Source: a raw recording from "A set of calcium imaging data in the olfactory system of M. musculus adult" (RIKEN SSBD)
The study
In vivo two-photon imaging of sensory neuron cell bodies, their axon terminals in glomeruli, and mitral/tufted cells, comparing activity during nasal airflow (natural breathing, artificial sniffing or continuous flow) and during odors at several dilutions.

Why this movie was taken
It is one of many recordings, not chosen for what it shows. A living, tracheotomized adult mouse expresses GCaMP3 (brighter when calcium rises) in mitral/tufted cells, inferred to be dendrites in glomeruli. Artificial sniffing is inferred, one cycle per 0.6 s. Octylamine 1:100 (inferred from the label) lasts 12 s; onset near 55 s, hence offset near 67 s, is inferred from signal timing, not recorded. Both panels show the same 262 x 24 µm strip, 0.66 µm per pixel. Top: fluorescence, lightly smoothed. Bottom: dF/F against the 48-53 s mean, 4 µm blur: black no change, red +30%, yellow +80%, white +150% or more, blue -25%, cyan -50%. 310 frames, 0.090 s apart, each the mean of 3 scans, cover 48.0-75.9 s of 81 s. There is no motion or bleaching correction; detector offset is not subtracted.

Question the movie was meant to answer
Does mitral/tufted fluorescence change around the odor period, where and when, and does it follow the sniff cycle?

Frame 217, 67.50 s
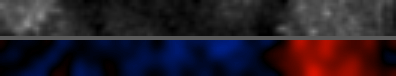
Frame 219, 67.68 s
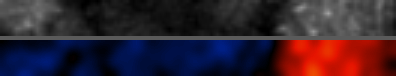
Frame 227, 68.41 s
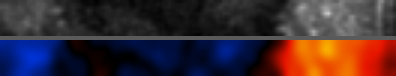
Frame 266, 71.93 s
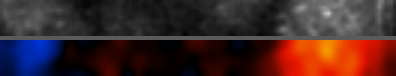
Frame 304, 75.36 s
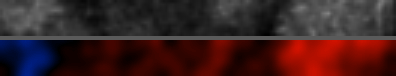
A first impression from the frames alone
The glomerulus with the more sustained odor response falls below rest and loses its airflow rhythm for at least 8 s. Seen: it drops from sniff crests of about 22% at 66.96 s to baseline by 67.50 s and to 15-20% below rest at 68.41 s, and remains 10-12% low at the end with little rhythm. The deficit fills the patch that responded. Inference: its pre-odor fluorescence probably included tonic airflow-driven calcium, which is now absent. The far glomerulus might inhibit it, since one rises as the other sinks, but the pairing is imperfect: far activity falls from about 65% to 17-28% while this deficit recovers only partly, and both were strongly active together at 56 s. A slow loss of sensory excitability after odor fits the lost rhythm better.

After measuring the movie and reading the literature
Odor-driven glomerulus falls silent after odor ends
In all four recordings of one spot in a mouse's smell centre, a patch excited by a 12-second odor drops about 14-20% below its resting brightness when the odor ends and follows the air pulses far less than its neighbours do for several seconds; why is untested.

First, the limits. Tests that could decide the cause (sensory-axon imaging, airflow stopped, weak odor after offset, blocked inhibition) could not be run, nor could another odor or mouse be compared. What follows is one glomerulus in one field, seen in 4 of 4 recordings.

Before odor, this brightest glomerulus pulses at the sniff rate, 1.66 Hz. Octylamine excites it, and it follows odor sniffs until the end. Its fluorescence then decays with a time constant of 0.47 s, through rest, to about -14% in this movie, reaching only -10% by the end. The other three trials fall 17-20%. The drop is also present in the less-smoothed gray panel at three region sizes.

Its rhythm drops from 3.8 to 0.4 just after odor and then returns weakly. With equal windows, median rhythm falls to 21-32% of its earlier value in the four trials. Two neighbouring regions also weaken, but to 57-78%, so the loss is selective in degree, not exclusive. In this movie 2 of 14 later windows overlap the lowest earlier ones. 'At least 8 s without rhythm' is therefore too strong.

Motion, duplicated frames, bleaching and clipping do not explain it. Scan averaging leaves nearly seven frames per cycle and treats all regions alike; blur and baseline choice affect size only. The excerpt ends before recovery.

The first reader's interpretation is partly supported. Resting fluorescence evidently includes removable activity: level and rhythm fall together, and before odor they rise together within trials. Across trials the floor is steadier than the baseline. But rhythmic drive accounts for only a third to a half of the deficit, and the trial correlations rest on four points and are confounded.

Inhibition from the rebounding far glomerulus is not needed to start the fall: half the fall precedes half the rise in 4 of 4 trials. Recovery is slower than far decay in 3 of 4, and uninformative in the fourth. Yet the signals begin to change within 0.2 s and are inversely correlated, so a contribution remains open. I favour reduced sensory sensitivity at about 50%, lateral inhibition 25%, local after-inhibition 20%; all are inference.

The source, probably Iwata et al. 2017, could not be read and may plot this. The nearest paper opened, PMC4585128, shows peripheral habituation of later odor responses. What is left as new is modest: a below-rest level with selective weakening of airflow rhythm immediately after odor.

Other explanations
1. Inhibition from the far or other offset-excited glomeruli (about 25% as main cause; may contribute).
For: onsets of far rise and near fall are within about 0.2 s; inverse correlation after offset, r -0.41 to -0.85; across trials deficit versus far rebound r 0.92, n = 4, confounded by baseline (0.99 with far rebound).
Against: half-fall precedes half-rise by 0.45-0.55 s in 4 of 4, though a small early rise could already inhibit. Recovery is slower than far decay: tau 20.9, 20.6, 14.5 s with intervals above the far intervals in 3 of 4 trials; in FOV2_10 the interval is unbounded, so it is uninformative. A 6-13% deficit remains when extrapolated to zero far signal. The intervening strip rises rather than falls.
2. Local after-inhibition or mitral/tufted afterhyperpolarization (about 20%). For: same glomerulus, slow recovery. Not separated from peripheral adaptation by any test here.
3. Bleaching, focus, motion or airflow stopping (below 5%). Against: checks. A modest airflow weakening is not excluded by the reduced rhythm elsewhere, but far-glomerulus rhythm of 1.5-6.4 after odor shows airflow continues.

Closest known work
Nearest: PMC4585128 (opened, passages): 30-s odor lowers later glomerular odor responses for minutes in GCaMP2 mice, attributed to peripheral adaptation. Same: loss after prolonged odor. Left as new: resting fluorescence below baseline with selective weakening of airflow rhythm right after offset; not in the passages read.
PMC8059884 (opened): suppressive mitral/tufted calcium usually accompanies glutamate below baseline. Differs: scored during odor and to 0.5 s after.
PMC13116878 (opened): glomerulus-specific basal activity, partly airflow-driven. Differs: no offset deficit in passages read.
PMC4219419 (opened): mitral cells occasionally show off-responses, like the far glomerulus. Differs: excitation.
PMC3578271 (opened): juxtaglomerular OFF and inhibited responses.
PMC7378796 (opened): sniff-locked sensory and mitral/tufted activity; no post-odor loss in passages read.
PMC3610170, PMC11908152, PMC8127944, all opened: no match in passages read.
Patterson et al. 2013 (afterimage; remembered lead, cited) not found in search 24.

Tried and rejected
- Bleaching, drift, focus, duplicated frames, clipping: rejected. Clipping affects bright odor frames only.
- Processing: averaging three scans gives about 6.7 frames per sniff cycle, so it cannot alias away the rhythm, and neighbours treated identically keep it. The 4 µm blur and the 48-53 s baseline could change the size; the less-smoothed gray panel and three ROI widths give the same drop. The excerpt ends at 75.9 s, so full recovery is unseen and recovery times are extrapolated.
- Airflow stopping: rejected by other regions' rhythm.
- Slow GCaMP decay alone: explains the approach, not a floor below rest.
- All of the deficit being rhythmic drive: rough model gives a third to a half.
- Far inhibition as sole cause: disfavoured, not excluded.
- Trial-level correlations to choose a cause: inconclusive; n = 4, mutually confounded.
- 'Rhythm loss only in this glomerulus': rejected; other regions lose 22-43%.

